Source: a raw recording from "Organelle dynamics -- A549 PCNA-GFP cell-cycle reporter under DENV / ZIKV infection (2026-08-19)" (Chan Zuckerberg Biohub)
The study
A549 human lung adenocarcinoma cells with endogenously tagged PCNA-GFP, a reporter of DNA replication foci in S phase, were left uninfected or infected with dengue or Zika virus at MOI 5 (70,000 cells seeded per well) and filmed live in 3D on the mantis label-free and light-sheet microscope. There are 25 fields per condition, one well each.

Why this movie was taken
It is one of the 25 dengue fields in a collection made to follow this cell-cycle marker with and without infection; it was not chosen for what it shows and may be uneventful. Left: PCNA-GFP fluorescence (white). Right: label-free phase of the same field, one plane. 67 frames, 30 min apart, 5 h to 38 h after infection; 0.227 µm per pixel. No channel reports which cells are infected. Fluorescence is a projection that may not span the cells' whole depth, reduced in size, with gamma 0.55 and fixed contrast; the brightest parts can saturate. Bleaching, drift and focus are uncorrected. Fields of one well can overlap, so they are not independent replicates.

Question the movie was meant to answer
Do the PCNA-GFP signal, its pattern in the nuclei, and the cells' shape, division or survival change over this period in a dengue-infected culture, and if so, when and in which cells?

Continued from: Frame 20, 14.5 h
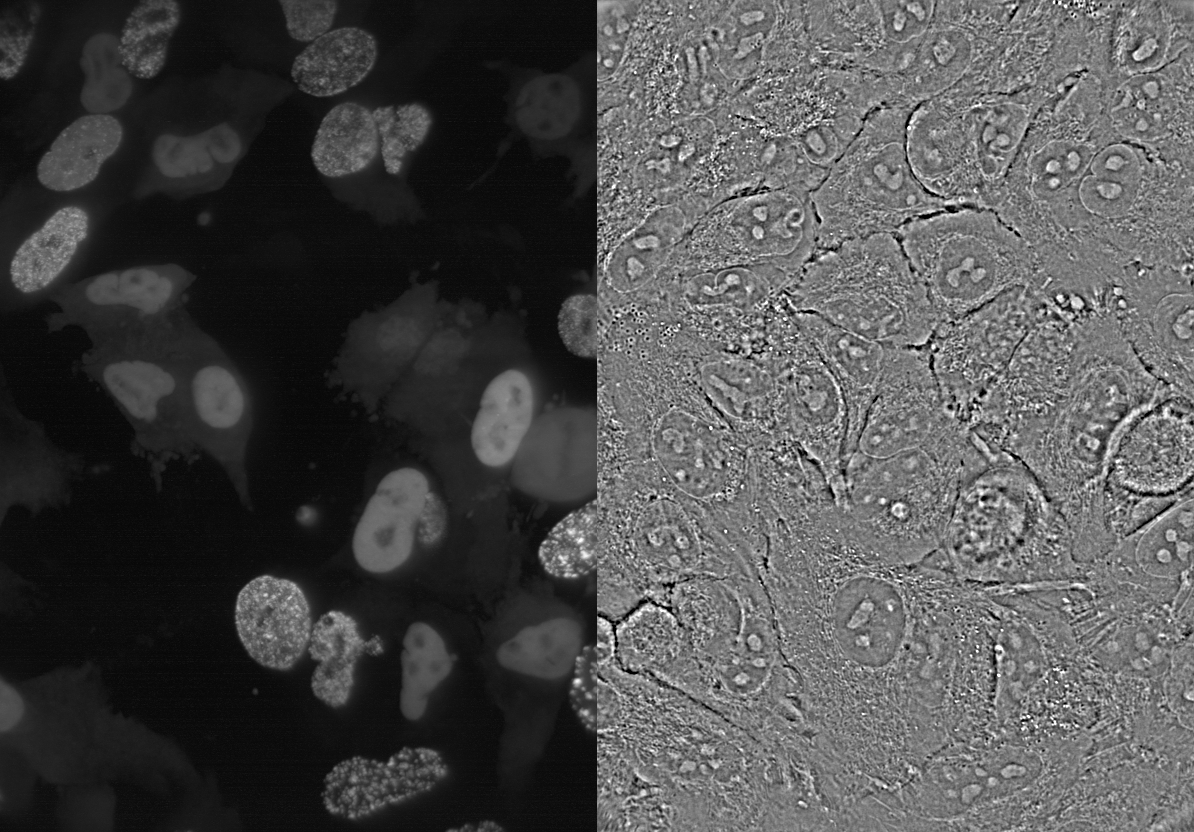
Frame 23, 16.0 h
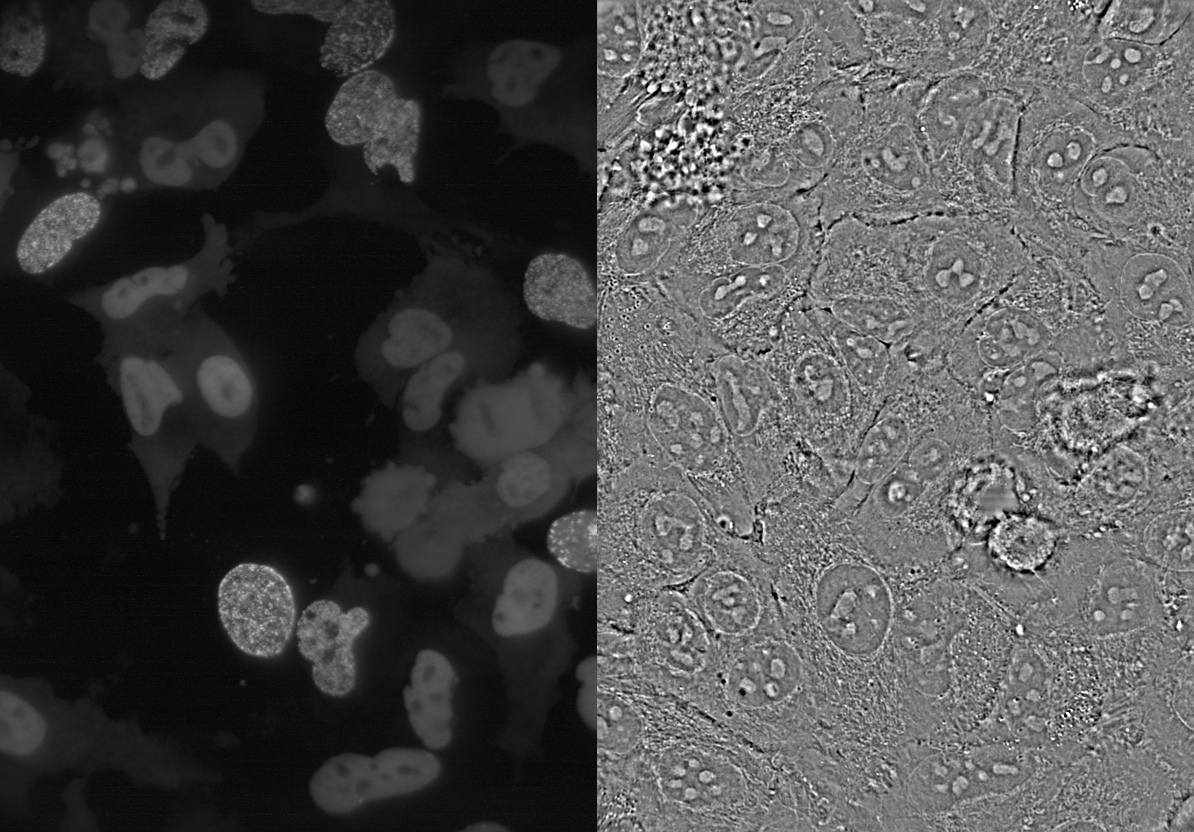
Division continues, but cells at the upper left are now dying, the first clear deaths here. One nucleus shrinks and turns angular by 15.5 h while still carrying scattered PCNA-GFP foci, as phase shows the cell boiling into refractile blebs. By 16.0 h its PCNA lies in several dim round bodies, fitting apoptotic fragmentation rather than division, and probably striking before replication had finished. The smooth-nucleus neighbour above it begins blebbing by 16.0 h. Dengue or signals from the first cell are possible causes, but infection status is unknown.

The remaining right-hand partner finally rounds up by 15.5 h, after about 4.5 h of smooth G2; its sister is already respreading around a re-forming nucleus. The cell below centre rounds simultaneously, within 1 to 2 h of finishing S, and becomes two blebbing bodies, probably daughters. I lose the overlying granular cell's punctate nucleus, so its fate stays open. The central daughters' nuclei refill with PCNA, supporting resumed import.

The elongated bottom nucleus goes from bright clusters at 15.0 h to smooth at 16.0 h, completing S. The lobed nucleus's satellite now appears joined to it, favouring a nuclear bud over my earlier micronucleus reading.

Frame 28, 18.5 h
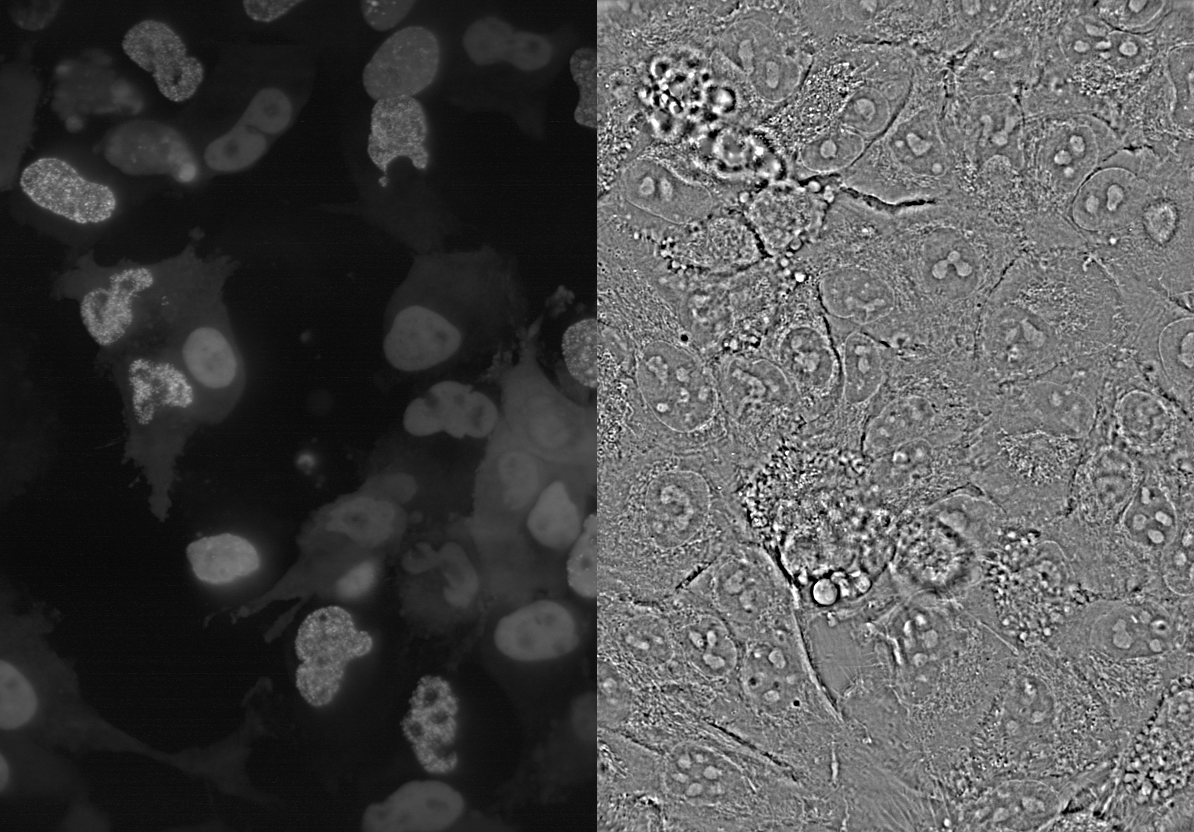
Another GFP-positive cell now dies after losing its replication foci. The large oval nucleus below and left of centre, replicating since 7.0 h, loses most of its PCNA-GFP foci by 17.0 h and is almost smooth by 18.0 h. Other nuclei here passed through a coarse late-S pattern first, but this one faded from fine foci, so its forks may have stalled rather than finished. By 18.5 h it is abruptly smaller, angular and brighter, while phase shows the cell retracted, granular and blebbing. Mitotic rounding would disperse PCNA, so nuclear condensation is likelier. At upper left, the blebbing neighbour of the first dying cell has broken into dim bodies by 16.5 h. A compact bright body between nearby daughters may be the lost granular cell's condensed nucleus. No infection marker links these to dengue.

Cycling continues around them. Both mitoses at 16.0 h yield respreading daughters with faint, refilling nuclei; one lower nucleus is crescent-shaped. In the left cluster, one nucleus gains foci from 16.5 to 17.0 h and another by 18.0 h, while their neighbour stays smooth. The elongated lower-right nucleus also enters S at 17.0 h. At upper left, a GFP-dim cell rounds and becomes two granular bodies, probably by dividing.

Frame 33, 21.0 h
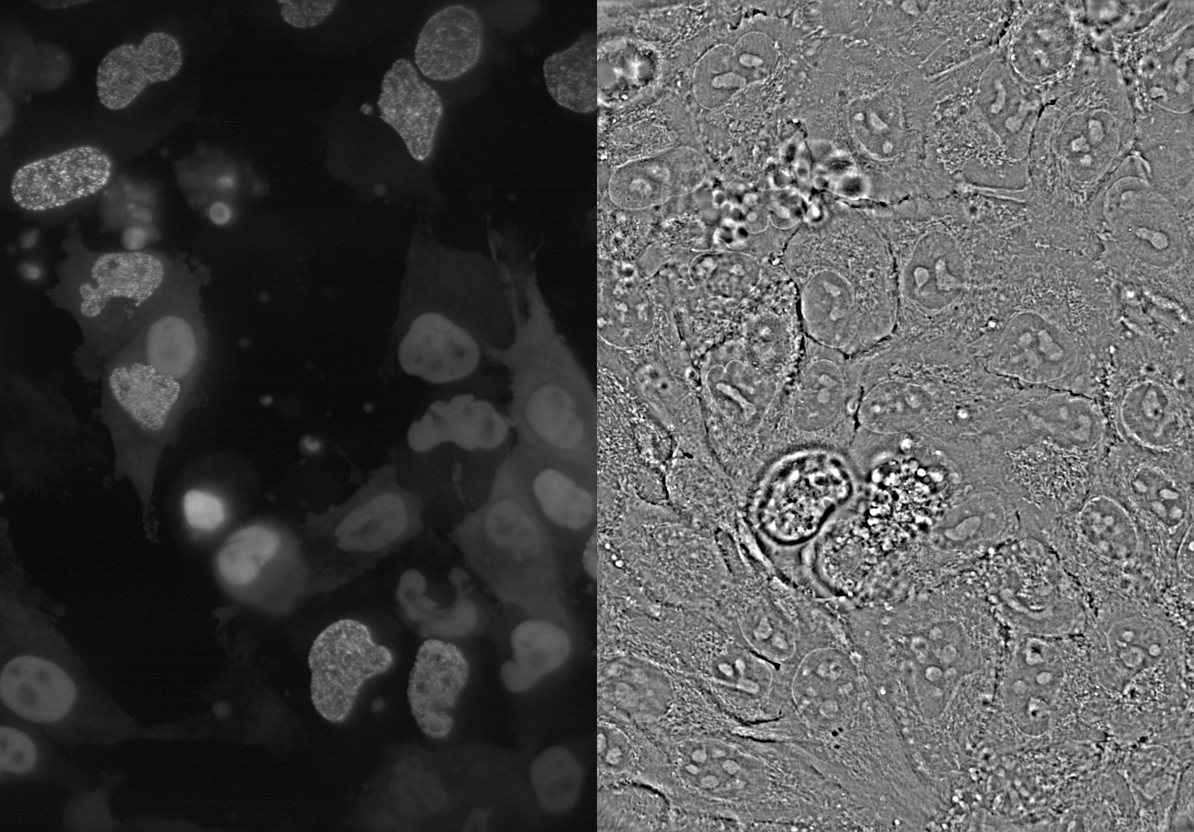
Deaths are accumulating while other cells keep cycling. The cell that condensed after losing its replication foci goes on shrinking: its PCNA-GFP concentrates into one compact nucleus as phase shows it detach into a rounded, granular body by 21.0 h. This supports death rather than mitosis. At upper left, a neighbour of the earlier dying cells, with a smooth bilobed nucleus at 18.5 h, retracts and blebs by 19.0 h, and its PCNA lies in round fragments by 19.5 h. That speed fits apoptosis; dengue or signals from dying neighbours could contribute, but neither is shown.

The compact body I took for a condensed nucleus slides across a daughter cell and at 21.0 h shows a nucleus within cytoplasm, so it is a rounded, loosely attached cell.

The upper nucleus of the top pair, in S since 8.0 h, is nearly smooth from 18.5 to 20.0 h, then regains fine foci by 20.5 to 21.0 h. Replication there probably stalled and resumed. The elongated lower-right nucleus and the left cluster's two replicating nuclei progress from clumpy to finer, more even foci. At the left, a GFP-dim cell loses its nucleoli at 20.0 h, rounds at 20.5 h and has flattened again by 21.0 h, probably dividing.

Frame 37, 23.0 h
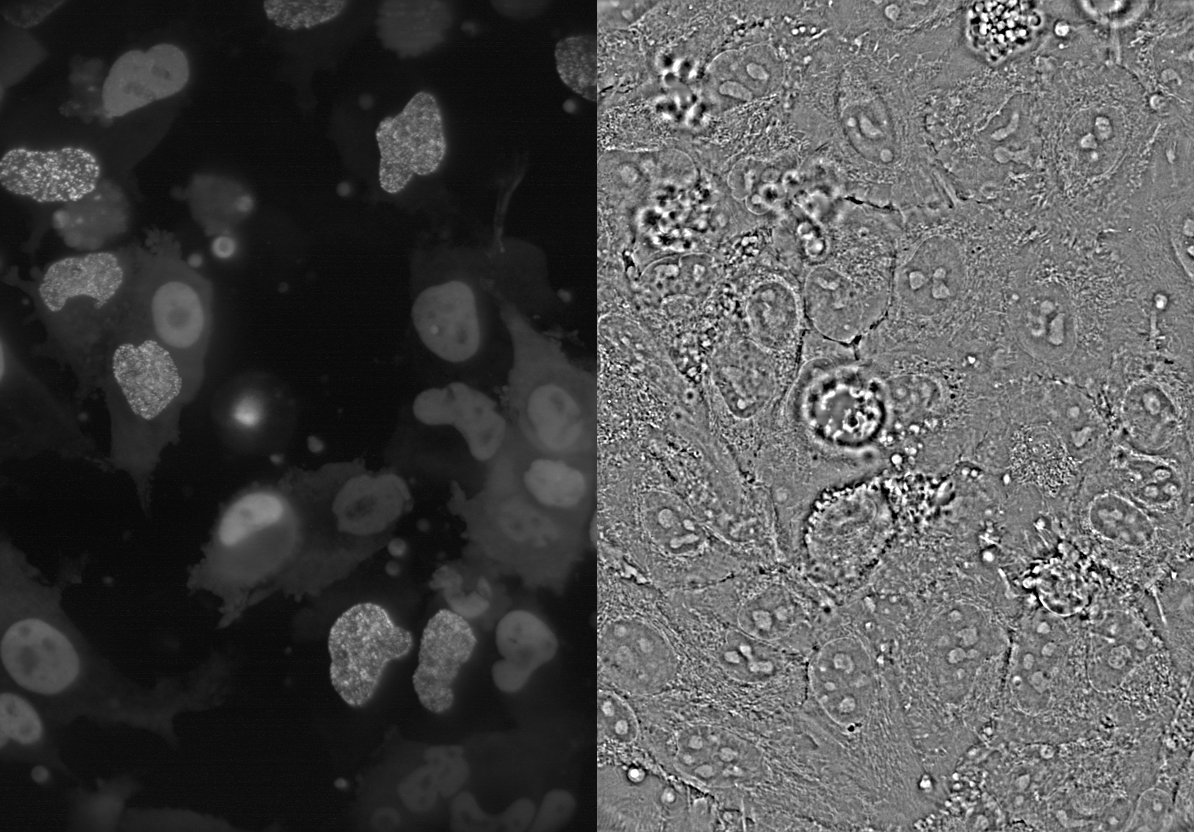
Death now also reaches a cell in S phase. The upper nucleus of the top pair, which had just regained PCNA-GFP foci, collapses between 21.0 and 21.5 h into a dim, diffuse body as phase shows a refractile, blebbing mass. Dividing in mid-replication is unlikely, so apoptosis probably struck while forks were active. Below right, the cell with the crescent-shaped nucleus retracts and blebs by 23.0 h, its PCNA-GFP breaking into small bodies, so it is probably dying too. Late in dengue infection such losses are plausible, but infection status remains unknown.

The compact nucleus of the already dying cell shrinks and dims. In contrast, the rounded cell beside it flattens and extends a ragged margin around a bright nucleus, so it is reattaching rather than dying.

Replication continues elsewhere. The bilobed upper-left nucleus, in S since 13.5 h, loses its fine foci between 22.0 and 23.0 h while its total PCNA hardly changes. It shows no coarse late-S stage first, so a pause is as likely as completion. Its elongated neighbour keeps bright, coarse foci, and the left cluster and lower-right pair are still replicating. I see no clear new mitosis.

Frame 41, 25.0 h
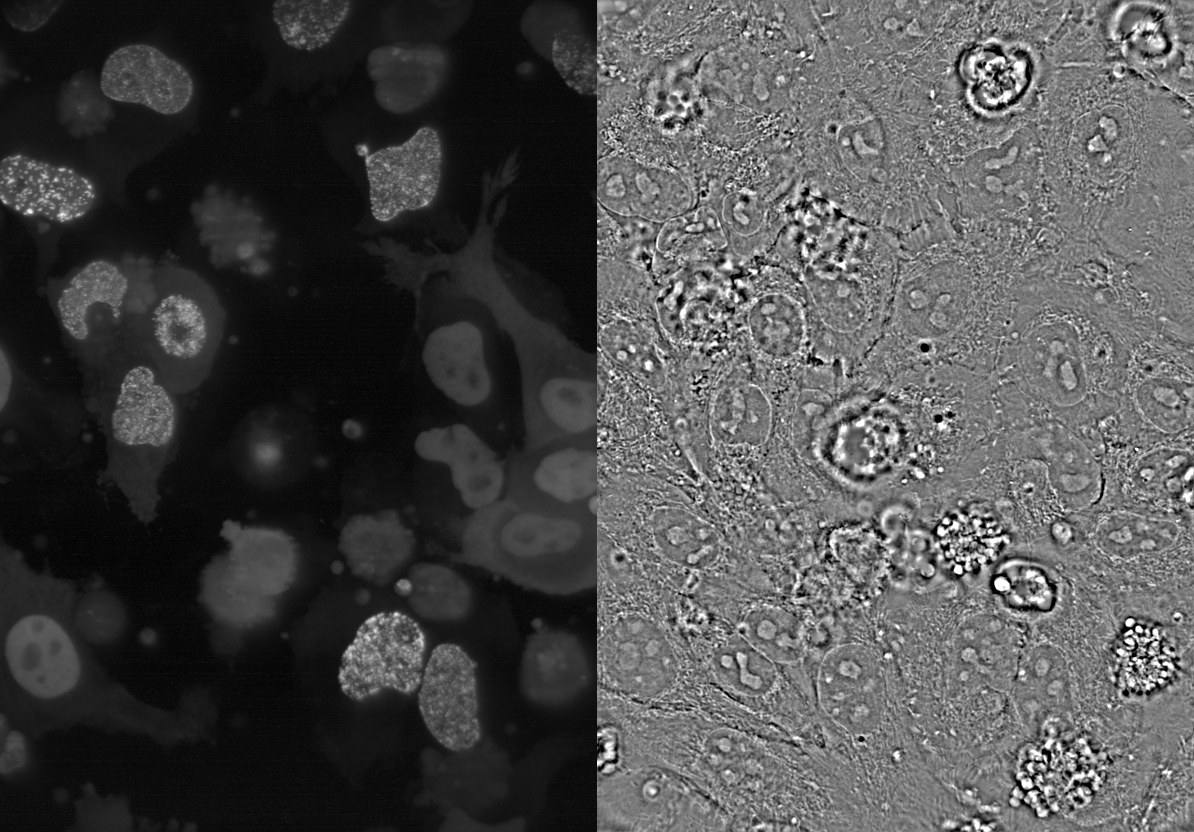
Death now spreads faster, while surviving cells still replicate and divide. The smooth-nucleus cell below centre retracts and blebs between 24.0 and 24.5 h. The indented lower-right nucleus shrinks by 24.0 h and becomes a dim body in a refractile, granular cell; a similar cell appears near the bottom by 25.0 h. This speed fits apoptosis. The crescent-nucleus cell's blebs give way to a smooth refractile body by 24.5 h, perhaps swelling as its membrane fails. Dengue could explain the clustering, but infection status is unknown.

The reattached bright cell enters mitosis: chromosomes exclude PCNA-GFP as a metaphase bar at 23.5 h, and it elongates and pinches by 24.0 h. By 25.0 h it is one lumpy mass, so overlapping daughters, failed cytokinesis or death all remain possible.

The left cluster's smooth nucleus enters S by 24.0 h, while the elongated left nucleus develops fewer, coarser foci, suggesting later S. The upper-left nucleus regains its fine foci by 24.0 h after about an hour without them. It had been replicating since 13.5 h, so this is resumption, not a first entry into S: clamps left the DNA and were loaded again, as a transient fork stall or checkpoint might cause.

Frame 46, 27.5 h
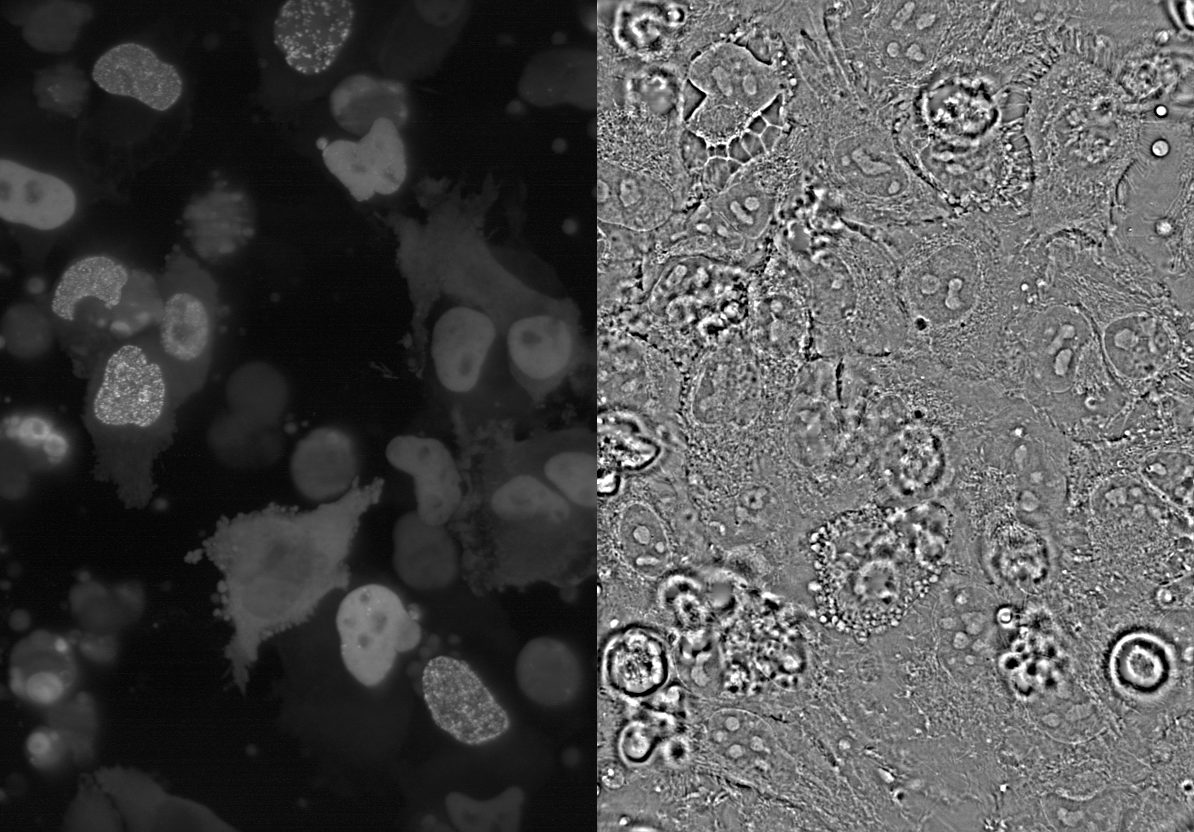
Replication and death run side by side: three nuclei lose their foci while two more cells die. The elongated left nucleus and one of the lower pair pass through large bright PCNA-GFP foci, then become smooth by 27.0 and 27.5 h, completing S. The irregular upper-right nucleus is smooth by 26.0 h without so clear a coarse stage. The other lower nucleus keeps replicating.

A left-edge cell blebs by 25.5 h. The smooth-nucleus cell at lower left follows, condensing between 25.5 and 26.0 h and fragmenting, fitting apoptosis. Older corpses lose their granular surface and become smooth, dim and rounded, probably from membrane failure after apoptosis. Dengue remains a possible, unproven cause.

The mitotic cell rounds as one body, then respreads by 27.5 h with diffuse PCNA and hints of two nuclear outlines. No second daughter separates, so failed cytokinesis is now likelier than death.

At upper left, the still-replicating cell fills with large, clear polygonal compartments from about 25.5 to 26.0 h. Faint cytoplasmic PCNA surrounds them like lace, so they are probably vacuoles inside the cell rather than gaps beside it. Swollen ER or endosomes could be the source.

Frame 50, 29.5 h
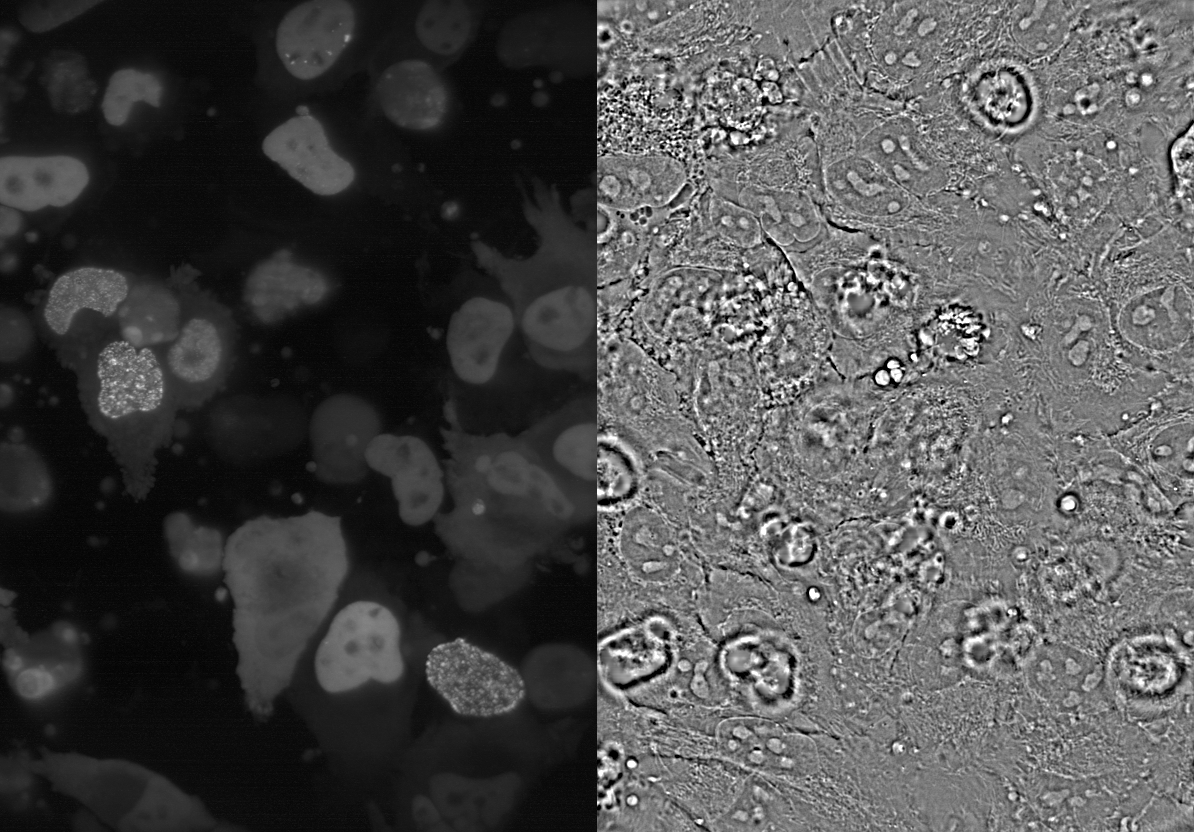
Death now takes a vacuolated cell that had just lost its replication foci. The upper-left nucleus becomes smooth between 27.5 and 28.5 h, again without a coarse late-S stage, while phase still shows large clear vacuoles around it. By 29.5 h the nucleus is small and angular within a blebbing mass, so vacuolation preceded death in this cell by about three and a half hours. A GFP-dim cell in the upper middle goes from flat, with clear nucleoli, to a cluster of blebs between 28.0 and 28.5 h, then compacts. That speed fits apoptosis; dengue's role remains untested.

Survivors still progress. At the top, the nucleus gathers its clamps into fewer, brighter foci, then keeps only a few dots at 29.5 h, nearly completing S. The notched left-cluster nucleus coarsens, possibly moving toward later S. At the upper right, a GFP-dim cell divides: at 28.0 h two contracted bodies pull apart on retraction fibres, and both are flattening by 28.5 h.

The cell with suspected failed cytokinesis draws in its processes and still keeps PCNA diffuse, with a darker centre, over five hours after metaphase. Earlier daughters refilled their nuclei sooner, so nuclear reassembly or import is probably impaired.

